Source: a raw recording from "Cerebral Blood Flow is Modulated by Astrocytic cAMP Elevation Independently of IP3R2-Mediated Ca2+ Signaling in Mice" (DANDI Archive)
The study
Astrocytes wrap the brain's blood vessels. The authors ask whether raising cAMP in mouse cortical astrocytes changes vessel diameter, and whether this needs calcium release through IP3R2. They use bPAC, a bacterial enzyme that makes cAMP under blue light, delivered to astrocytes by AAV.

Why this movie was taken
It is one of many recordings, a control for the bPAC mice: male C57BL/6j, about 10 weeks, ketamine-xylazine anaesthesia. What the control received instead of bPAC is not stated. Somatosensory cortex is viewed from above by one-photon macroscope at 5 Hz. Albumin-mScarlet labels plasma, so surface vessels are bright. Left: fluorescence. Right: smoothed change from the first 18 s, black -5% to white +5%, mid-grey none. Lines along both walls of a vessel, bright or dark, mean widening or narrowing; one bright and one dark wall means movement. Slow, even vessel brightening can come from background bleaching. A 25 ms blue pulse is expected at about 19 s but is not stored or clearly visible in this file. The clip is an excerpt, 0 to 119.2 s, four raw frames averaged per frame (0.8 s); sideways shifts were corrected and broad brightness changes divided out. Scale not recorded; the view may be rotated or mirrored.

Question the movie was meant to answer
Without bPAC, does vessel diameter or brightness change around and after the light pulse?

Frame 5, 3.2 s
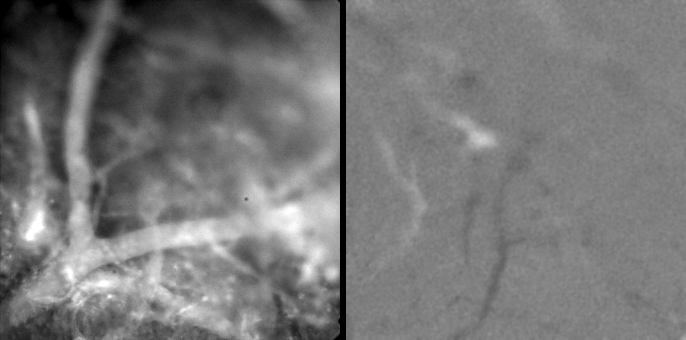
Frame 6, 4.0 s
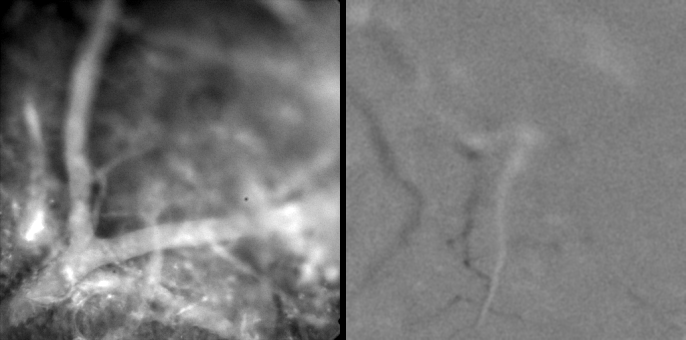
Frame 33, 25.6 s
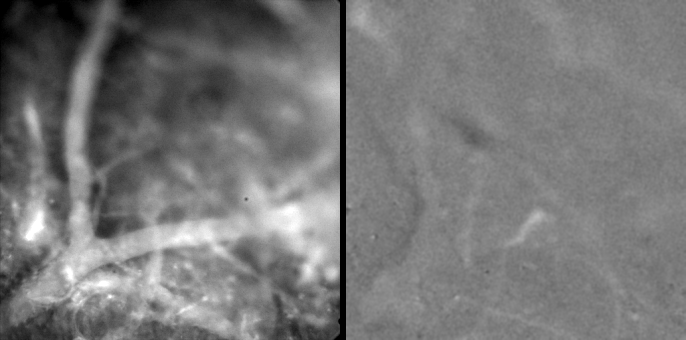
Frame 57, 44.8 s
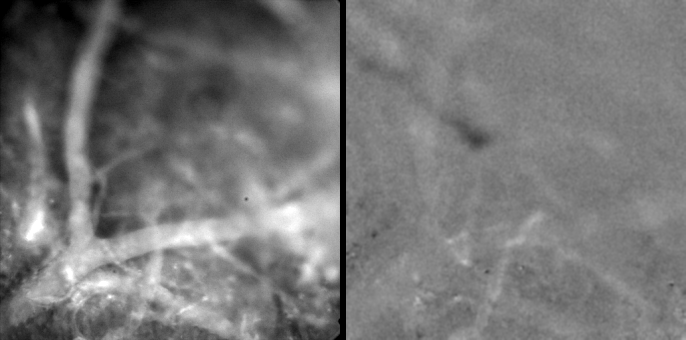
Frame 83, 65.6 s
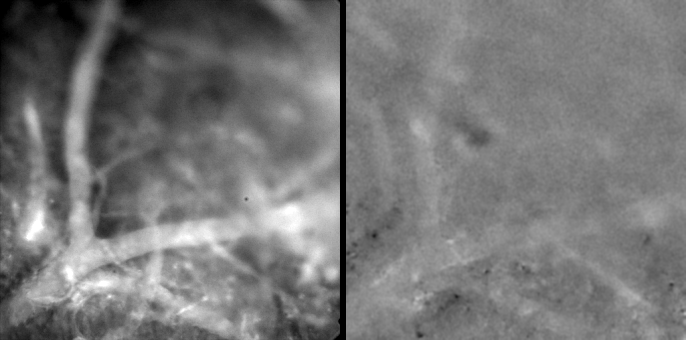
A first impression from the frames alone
The curved vessel carries short bright pulses in one fixed order, and they grow and become bright-only with time. Seen: at 0-4 s the vessel swings both dark and pale (dark 0.0 and 4.0 s, pale 3.2 s) at low contrast. By 77.6, 84.8, 95.2 and 115.2 s it gives strong bright flashes with little matching dark phase, and the far segment leads the segment past the bend. The notes cover the order and rhythm, but not the change of waveform from two-sided to one-sided. Inference: plasma-rich boluses released into this vessel would be brief and bright. A heartbeat slowed by 5 Hz sampling could also look one-sided, but its growing contrast would need stronger pulsation or a change in vessel filling. Lightening anaesthesia is another guess.

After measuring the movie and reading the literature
Bright pulses travel along a faint vessel
In one anaesthetised control mouse, 28 short bright pulses ran along a faint vessel about every four seconds, always in the same order in the 23 large ones; they were bright-only from the start and came in bouts rather than growing, and whether they are plasma-rich blood or a passing widening is not settled.

What cannot be tested comes first: there is no red-cell tracking, calibre, ECG or breathing record, so the cause is open. One test went against the favoured cause: larger pulses are also wider (r 0.40-0.81), as a passing widening would predict.

The pulses themselves are real. A faint curved vessel beside the first trunk brightens 28 times in two minutes, and 17 of 27 intervals are 4.0 s. In 23 of 23 large pulses the far segment leads the segment below the bend, by about half a second. The delay builds smoothly along the vessel, almost identically in both halves. The brightening is one hump on the axis, so sideways movement does not explain it.

The first reader's main claim fails. The vessel is bright-only from the start: skew is higher early than late, and peak-to-trough ratio is steady. The early dark frames are the resting floor, which sits below zero because the first 18 s, pulses included, define zero; the floor then climbs. Heights average 1.64, 0.76, 2.69 and 1.74% in successive bouts. First and last do not differ (p 0.41), though a weak rise is not excluded (p 0.07).

Two neighbouring branches and their trunk dim as the vessel brightens (r -0.60 to -0.73), also in sequence. With a plasma tracer, uneven sharing of red cells between linked vessels would do this. But other neighbours brighten in step, connections were not traced, and opposition was found in 0 of 2 testable pairs in other controls. I put plasma slugs at about 45% and travelling widening at 33%. A constant heartbeat slowed by 5 Hz sampling does not fit: 0 of 396 simulations varied enough in height. A varying beat remains possible.

Travelling skewed pulses occur in 3 of 3 other controls, yet in only 4 of 13 vessel pieces. The two bPAC movies fluctuate too weakly to compare, so nothing follows about cAMP. Pulses precede the light pulse.

The source paper could not be found and the record does not mention the pulses. The nearest opened paper is PMC9270315, a theory of self-sustained oscillations from red-cell splitting that cites tumour and in-vitro cases. No search found this in vessels over mouse cortex. What is left as new is the setting: a modest result, and a possible contaminant of thinned-skull recordings.

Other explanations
1. A widening that travels along the vessel, active or passive. About 33%. For: width rises with height; a poorly visible vessel would show one hump; in-phase neighbours. Against: dark waves in adjacent branches at the same time; pulses often one or two frames long.

2. Heartbeat or breathing slowed by 5 Hz sampling. About 10%. For: 17 of 27 intervals are exactly five frames (4.0 s). Against: a simulated constant 5.25 Hz beat gave a height variation of 0.15-0.19 (max/min 1.8-2.3), against 0.53 (10.5) observed; 0 of 396 runs with matching interval regularity reached it. A side branch is unrelated in time (r -0.02) with its main frequency at 0.10 Hz; vessels in one film differ in main frequency. Those spectra are broad, and a beat of varying strength was not simulated, so not excluded.

3. Movement or focus shift. About 5%. Against: no wall pair; surroundings flat in pulse-triggered averages.

4. A systemic trigger, such as single deep breaths, setting timing alone. About 7%. Untested without a breathing trace; could coexist with either of the above.

5. Response to the blue pulse at about 19 s. Very unlikely: pulses run from 3.2 s, with no change at 19 s.

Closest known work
NEAREST: PMC9270315 (passages opened). Theory of self-sustained flow oscillations from uneven red-cell splitting in small networks; it cites in-vivo tumour vessels (Kimura 1996) and in-vitro work (Forouzan 2012). Same: rhythm without outside drive, linked branches. Differs: a model. Left as new here: travelling bright pulses, about 4 s apart and in bouts, in a vessel over mouse cortex; cause unproven.

PMC10487464 (passages opened): same tracer and macroscope type, skull thinned until dural vessels are observable. Passages read treat arteriole diameter; data resampled to 2 Hz.

PMC9606131 (passages opened): albumin-mScarlet method; red cells are dark stripes in single capillaries, supporting the contrast mechanism. No travelling plasma slugs in the passages read.

PMC11931294 (passages opened): meningeal and draining veins change with locomotion in awake mice; no spontaneous 4 s pulses in passages read.

PMC12698288 (passages opened): plasma labels by the same group; nothing similar in passages read.

PMC7571285, PMC6941945, PMC11480766 (not opened; abstracts): uneven red-cell sharing in microchannels.

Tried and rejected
- Waveform change and steady growth: rejected or unsupported with a sliding floor, skew and peak-to-trough ratio by period.
- Display scaling: the left panel agrees (r 0.9998), but both panels share raw data. Repeated frames: none in six movies.
- Chance skew: rejected.
- Constant-strength aliased heartbeat: 0 of 396 simulations matched; a varying one was not tested.
- Constant-width plasma slug: not supported, width rises with height.
- Opposed pairs in other controls: 0 of 2 testable. Cluster traces did show negative pairs there (to -0.63), but without a surrogate test.
- bPAC movies as a negative comparison: rejected as too weak in signal.
- Speed in mm/s: not calculated, scale unknown.

